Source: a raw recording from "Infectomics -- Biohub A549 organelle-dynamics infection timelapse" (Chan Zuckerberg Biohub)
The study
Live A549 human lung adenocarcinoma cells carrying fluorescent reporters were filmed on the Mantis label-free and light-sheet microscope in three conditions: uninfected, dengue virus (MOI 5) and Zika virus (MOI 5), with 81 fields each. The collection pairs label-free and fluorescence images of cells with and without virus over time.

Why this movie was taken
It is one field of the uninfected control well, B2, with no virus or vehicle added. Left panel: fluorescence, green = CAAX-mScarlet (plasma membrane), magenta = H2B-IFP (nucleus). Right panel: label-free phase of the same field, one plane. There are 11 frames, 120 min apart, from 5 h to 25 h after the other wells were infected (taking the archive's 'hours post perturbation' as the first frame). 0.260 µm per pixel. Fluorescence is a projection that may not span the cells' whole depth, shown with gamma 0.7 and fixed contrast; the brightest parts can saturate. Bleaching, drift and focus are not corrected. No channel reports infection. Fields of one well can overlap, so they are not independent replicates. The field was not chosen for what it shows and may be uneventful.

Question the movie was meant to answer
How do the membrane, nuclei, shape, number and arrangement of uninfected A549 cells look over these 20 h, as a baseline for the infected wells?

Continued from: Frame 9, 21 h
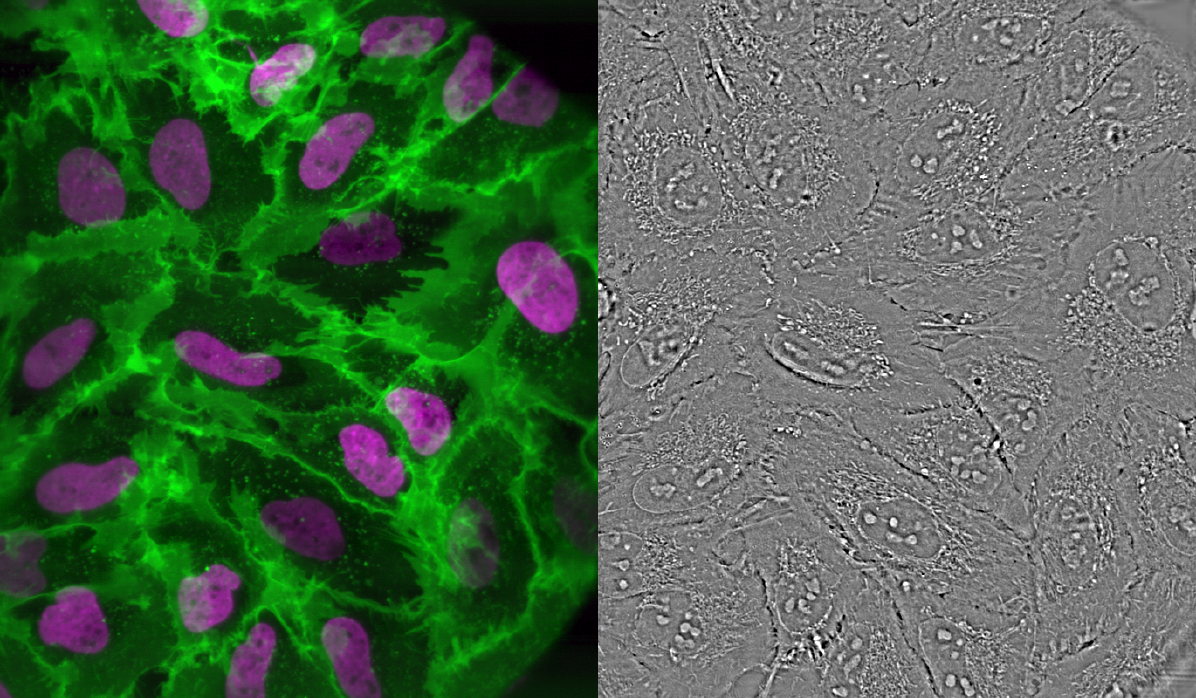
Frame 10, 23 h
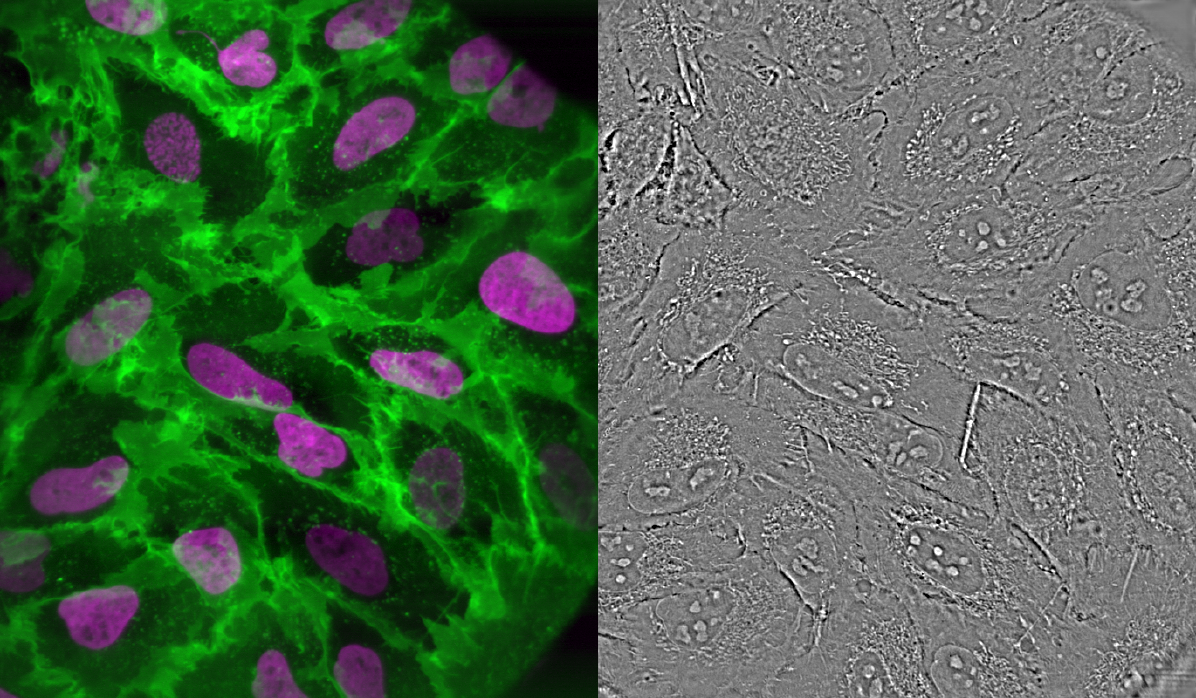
The crowded sheet is still dividing, with two neighbouring upper-left cells at different mitotic stages. One cell's intact nucleus has given way to two small, faint chromatin masses within a pair of thick, granular cell bodies split by a sharp cleft in phase. This most likely shows late mitosis or cytokinesis, before respreading; the chromatin may look dim because rounded cells rise beyond the projected depth. The paired bodies make apoptosis less likely. Beside it, another nucleus has become smaller and finely speckled and lost its visible nucleoli, fitting prophase, when chromatin condenses and nucleoli disassemble.

The likely daughters of the far-side cell have crawled apart, doubling their nuclear separation from 17 to 34 µm, with ragged CAAX membrane and a straight phase-bright ridge between them. Renewed adhesion and protrusion probably drive this.

Of the bridged sisters at the top, one is now deeply lobed and its curved H2B tail ends in a small knob facing a short stub on the other. The bridge has broken or its stretched middle has lost histone, as reported in other cells (PMC7347108).

Around the dim nucleus, CAAX-rich lamellae have replaced the serrated edge, while the nucleus has become deeply notched. The lower budded nucleus is now smoother, again suggesting reversible deformation.

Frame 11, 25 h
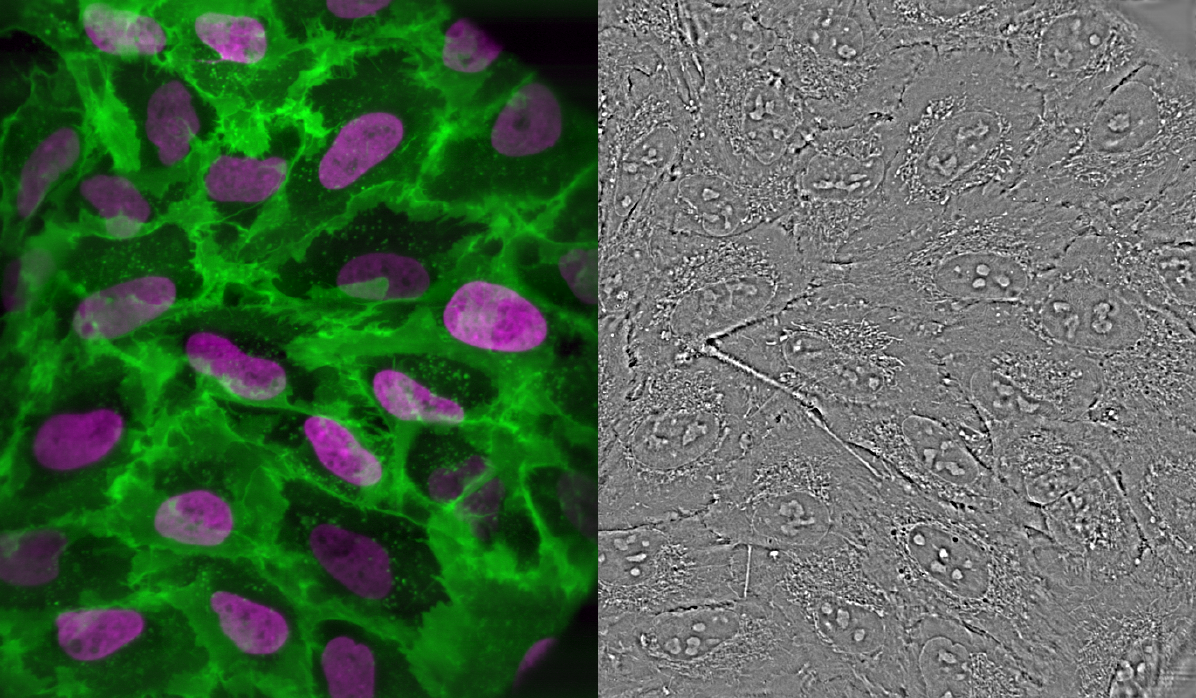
The crowded sheet completed another burst of divisions. At upper left, the two thick, cleft cell bodies have flattened, and the speckled nucleus beside them is gone; four modest-H2B nuclei with re-formed nucleoli now occupy the area. This supports late mitosis in the first cell and prophase in the second, which must have passed through mitosis and respread within two hours, though exact sister pairing is uncertain.

Toward the lower right, a faint, grainy nucleus has become two dim nuclei, fully separate in H2B, with a CAAX-rich strand and a straight phase border between them. This is most likely a third division completed in the interval.

The deeply notched dim nucleus is a smooth oval again, so that deformation too was reversible. The far-side cell's daughters have drifted partly back together, so their separation was not lasting. At the top, the lobed sister has rounded out but still carries a straight H2B tail about 8 µm long, so this remnant of the chromatin bridge has outlasted its division by at least six hours.

Over 20 h, nuclei in view have risen from about 14 to 29 through division and immigration, gaps have closed, and no cell visibly died: an active baseline, with an occasional segregation error.

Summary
A549 cells form a sheet by adhering, extending actin-driven lamellae, pulling their nuclei forward and dividing. At 5 h about fourteen nuclei lay in a sheet broken by gaps. The central cell divided between 5 and 7 h; its likely daughters blebbed, respread by 9 h and can be followed to 25 h as two dim-H2B cells that moved apart. Open substrate fell from roughly 12% of the field at 5 h to about 4% at 11 h and under 1% at 13 h as cells crawled into it, with smooth rims suggesting that contractile tension also contributed. The brightest-nucleus cell led this, its nucleus travelling nearly 90 µm by 15 h with puncta ahead. Once the sheet was nearly continuous, cells kept shifting and overlapping, and pinched or notched nuclei regained oval outlines.

Mitotic figures appeared at 17 h, with a probable metaphase and prometaphase, and further likely divisions completed by 21 and 25 h. Daughters flattened and re-formed nucleoli within about two hours. One pair at the top, probably divided between 15 and 17 h, stayed joined by a chromatin bridge at 19 h, and one sister kept an H2B tail to 25 h. By 25 h about 29 nuclei were in view through division and immigration. No cell visibly died.

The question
Partly answered. Uninfected cells kept mostly smooth nuclei with clear nucleoli, CAAX-rich ragged borders and flat bodies; transient blebs, rounding, speckled chromatin, lobed nuclei and an H2B thread also occurred without virus, so none alone should be read as infection. The 5, 11 and 15 h frames show gap closure; 7, 17, 19, 21, 23 and 25 h show division and recovery; 11 to 15 h and 23 to 25 h show reversible nuclear deformation; 19 to 25 h show the bridge and its remnant.

One field gives no population rate. Two-hour gaps hide most of mitosis and blur sister identity, cells cross the edges, and uncorrected bleaching prevents reading H2B or CAAX loss as biology.

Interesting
1. Nuclei repeatedly pinch or notch, then recover. Crowding and cytoskeletal forces may deform elastic nuclei, although the strongest pinch, at 11 h, came while gaps were still open. I am confident in the shape changes but not the cause; rotation could mimic some. Image volumes every few minutes with labelled lamin A and actin, with and without myosin inhibition.

2. Sharp-edged CAAX patches cross many nuclei, and lamellae advance and retract over the dim-nucleus cell, suggesting that neighbours crawl over or under one another rather than keeping strict junctional boundaries. Moderately sure, because projection removes depth. Test with mixed membrane colours, z-stacks and E-cadherin staining.

3. Two sister nuclei are joined by an H2B thread at 19 h; it is then drawn into a tail that lasts to 25 h. A chromatin bridge, stretched as the sisters crawl apart, is the likeliest reading, and in other cells actomyosin force is needed to break such bridges (PMC7347108). I am confident in the thread, less sure whether it broke or lost histone. Test with a BAF reporter at minute intervals.

4. Here the visible mitotic figures fall from 17 h on, after the gaps closed, so crowding does not arrest these cells. The timing is probably not set by closure: other fields of this well, some sparser, also show condensed figures mostly late, but some at 7 and 13 h. Track divisions across all uninfected fields at several seeding densities with a FUCCI reporter.

